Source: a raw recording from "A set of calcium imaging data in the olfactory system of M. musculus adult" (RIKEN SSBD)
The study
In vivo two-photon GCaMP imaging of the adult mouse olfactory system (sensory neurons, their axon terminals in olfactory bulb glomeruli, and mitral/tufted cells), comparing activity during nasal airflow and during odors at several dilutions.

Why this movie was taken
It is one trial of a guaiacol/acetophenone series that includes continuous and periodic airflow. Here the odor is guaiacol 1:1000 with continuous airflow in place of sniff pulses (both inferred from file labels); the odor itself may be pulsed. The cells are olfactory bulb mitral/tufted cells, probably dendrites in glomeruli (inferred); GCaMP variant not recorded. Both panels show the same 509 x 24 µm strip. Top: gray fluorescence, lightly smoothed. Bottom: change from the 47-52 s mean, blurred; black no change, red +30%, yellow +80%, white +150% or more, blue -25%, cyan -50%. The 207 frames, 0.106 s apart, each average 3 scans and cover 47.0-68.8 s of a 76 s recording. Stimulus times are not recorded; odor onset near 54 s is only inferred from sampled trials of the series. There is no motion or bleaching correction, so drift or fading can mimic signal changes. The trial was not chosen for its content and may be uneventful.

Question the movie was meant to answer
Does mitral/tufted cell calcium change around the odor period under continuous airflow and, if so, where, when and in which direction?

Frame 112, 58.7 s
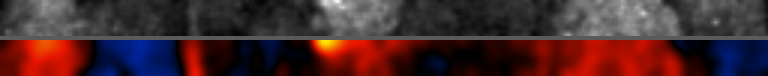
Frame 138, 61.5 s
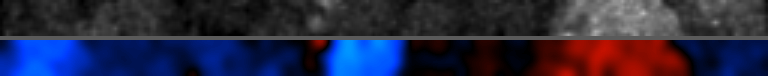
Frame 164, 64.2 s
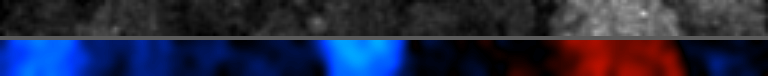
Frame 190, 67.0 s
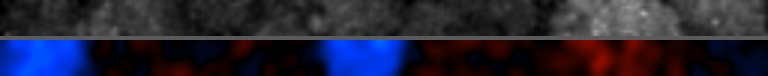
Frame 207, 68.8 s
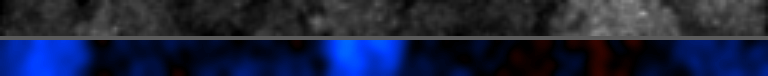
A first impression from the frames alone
Deep suppression of two responders lasts at least 8 s after excitation. Seen: both fall sharply below baseline by 61.3 s and remain below it at 68.8 s, with sharp glomerular borders, while the widest glomerulus stays bright. Known: this far outlasts GCaMP decay and a single fast inhibitory event; reduced sensory input, presynaptic inhibition and lasting postsynaptic inhibition are all possible. Inference: the odor may have removed tonic airflow-driven input from the glomeruli it excited.

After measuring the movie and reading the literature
Odor-driven glomeruli go dim for seconds afterwards
After about six seconds of odor, two strongly responding mouse olfactory-bulb glomeruli became much dimmer than before the odor in all six movies, and in the two movies with pulsed airflow they also largely stopped following the air pulses and then slowly recovered.

The cause cannot be tested here: sensory terminals were not imaged, no receptors were blocked, and the movies end before full recovery. What follows separates what is seen from that.

The observation is real. In the main movie the outer and compact glomeruli rise about 200%, then fall through their resting level to about 60% below it, and are still 50% and 41% below at 67-68.8 s. The decay after the last odor pulse has a time constant near 0.3 s. It repeats in 12 of 12 glomerulus-trials over six movies. The odor swap is the best control: the widest glomerulus stays above baseline after guaiacol but, once excited by acetophenone, falls to about -64% in 2 of 2 trials. Among strips excited over 100%, 44 of 61 (guaiacol) and 58 of 59 (acetophenone) end below -30%; among weakly excited strips, 0 of 131.

Could processing produce it? Three-scan averaging, smoothing, gamma and the missing offset cannot move the effect between glomeruli with the odor. Without offset subtraction the percentages are not absolute. White clipping (14-17% of compact pixels at guaiacol peaks) understates excitation; black clipping is negligible in the two main glomeruli. The excerpt ends early, so the duration is a lower bound.

Is airflow-driven input lost? The continuous-airflow movie cannot say. In both periodic trials the 0.6 s oscillation of the outer and compact glomeruli falls to 0.11-0.21 of its earlier size, 4 of 4, and returns along with brightness. All 20 suppressed strips lie at 0.07-0.36, below all 76 others (0.43-1.37). Airflow continues, because one neighbour oscillates more than before.

Several results limit this. The widest glomerulus, not suppressed, also halves its oscillation. The mid glomerulus, excited over 200%, keeps mean and oscillation. A narrow excited strip never falls below baseline. So strong excitation is not sufficient, and weakened airflow-locking is not unique to suppressed glomeruli. The joint, deep loss is shown for two glomeruli in two trials, probably in one animal.

I favor loss of sensory drive (about 60%), partly because acetophenone drives three regions below baseline while odor pulses still excite others. Inhibition within the same glomerulus (about 32%) remains open.

The likely source paper could not be opened. The nearest paper read, PMC13066794, already reports seconds-long post-odor suppression of excited mitral/tufted glomeruli in mice and doubts a purely sensory cause. What is left as new is the airflow-locked measurement, in a small sample.

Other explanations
1. Presynaptic (GABA-B or D2) or lasting postsynaptic inhibition within the activated glomerulus, about 32%. For: glomerulus-exact borders; would reduce mean and airflow-locked signal together. Against: long duration and collapse during acetophenone, neither decisive. Not excluded; a mixture with peripheral adaptation is plausible. Refuting test (terminal imaging, receptor block) not available.

2. Mitral/tufted after-hyperpolarization or calcium undershoot, about 5%. For: follows strong activity. Against: 8 s or more and loss of airflow-locked responses.

3. Lateral inhibition from other glomeruli as the main cause, about 2%. Against: 0 of 131 weakly excited strips fall below -30%. A weak version is possible: 23 of 131 fall below -15%, and the x 120-170 and x 255-310 regions fall about 20% in the main movie.

4. Focus, motion, bleaching or display artefact, about 1%. Against: the affected set changes with the odor, unexcited texture is stable, and the signal recovers.

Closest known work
PMC13066794 (opened, passages read), the nearest. Same: two-photon GCaMP6f of mitral/tufted dendrites in mouse glomeruli; ON-responding glomeruli are suppressed after odor offset, for seconds, with acetophenone among the odors. Differs: awake mice, no controlled airflow mentioned, and no test in the passages read of airflow- or sniff-locked input. Its authors argue that sensory-neuron inhibition is unlikely to be the sole cause, which weighs against my leading explanation. Left as new: only the measured joint loss and recovery of airflow-locked signal in two glomeruli.

PMC8059884 (opened): suppressive mitral/tufted responses mostly accompany reduced glutamate input, possibly sensory adaptation; not this after-effect.

PMC4585128 (opened): habituation after 30 s odor is peripheral; tests later odor responses, not basal undershoot.

PMC13116878 (opened): resting glomerular activity depends on airflow and sensory firing; basal maps only.

PMC11908152 (opened), PMC4219419, PMC7335155, PMC3610170: no matching test in the passages returned.

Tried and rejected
- My first version said airflow-locked signals vanish in responders only and that unexcited neighbours keep or gain theirs. Rejected by a check: the widest glomerulus halves its oscillation and the mid responder keeps it.
- My first version cited under 0.1% saturation for the whole image; locally 14-17% of compact pixels clip at the guaiacol peak. This affects excitation size, not the suppression.
- Mid-glomerulus acetophenone depth is approximate: 9-10% of its pixels are clipped black.
- Motion, focus, bleaching: rejected. Acetophenone registration is unreliable because responders fill the window (cc 0.82-0.88, apparent shift up to 0.8 px) and is not relied on.
- Loss of airflow after odor: rejected.
- Widest glomerulus as neutral control: rejected.
- First registration script failed, rerun. Source-paper searches failed; a last search was refused.

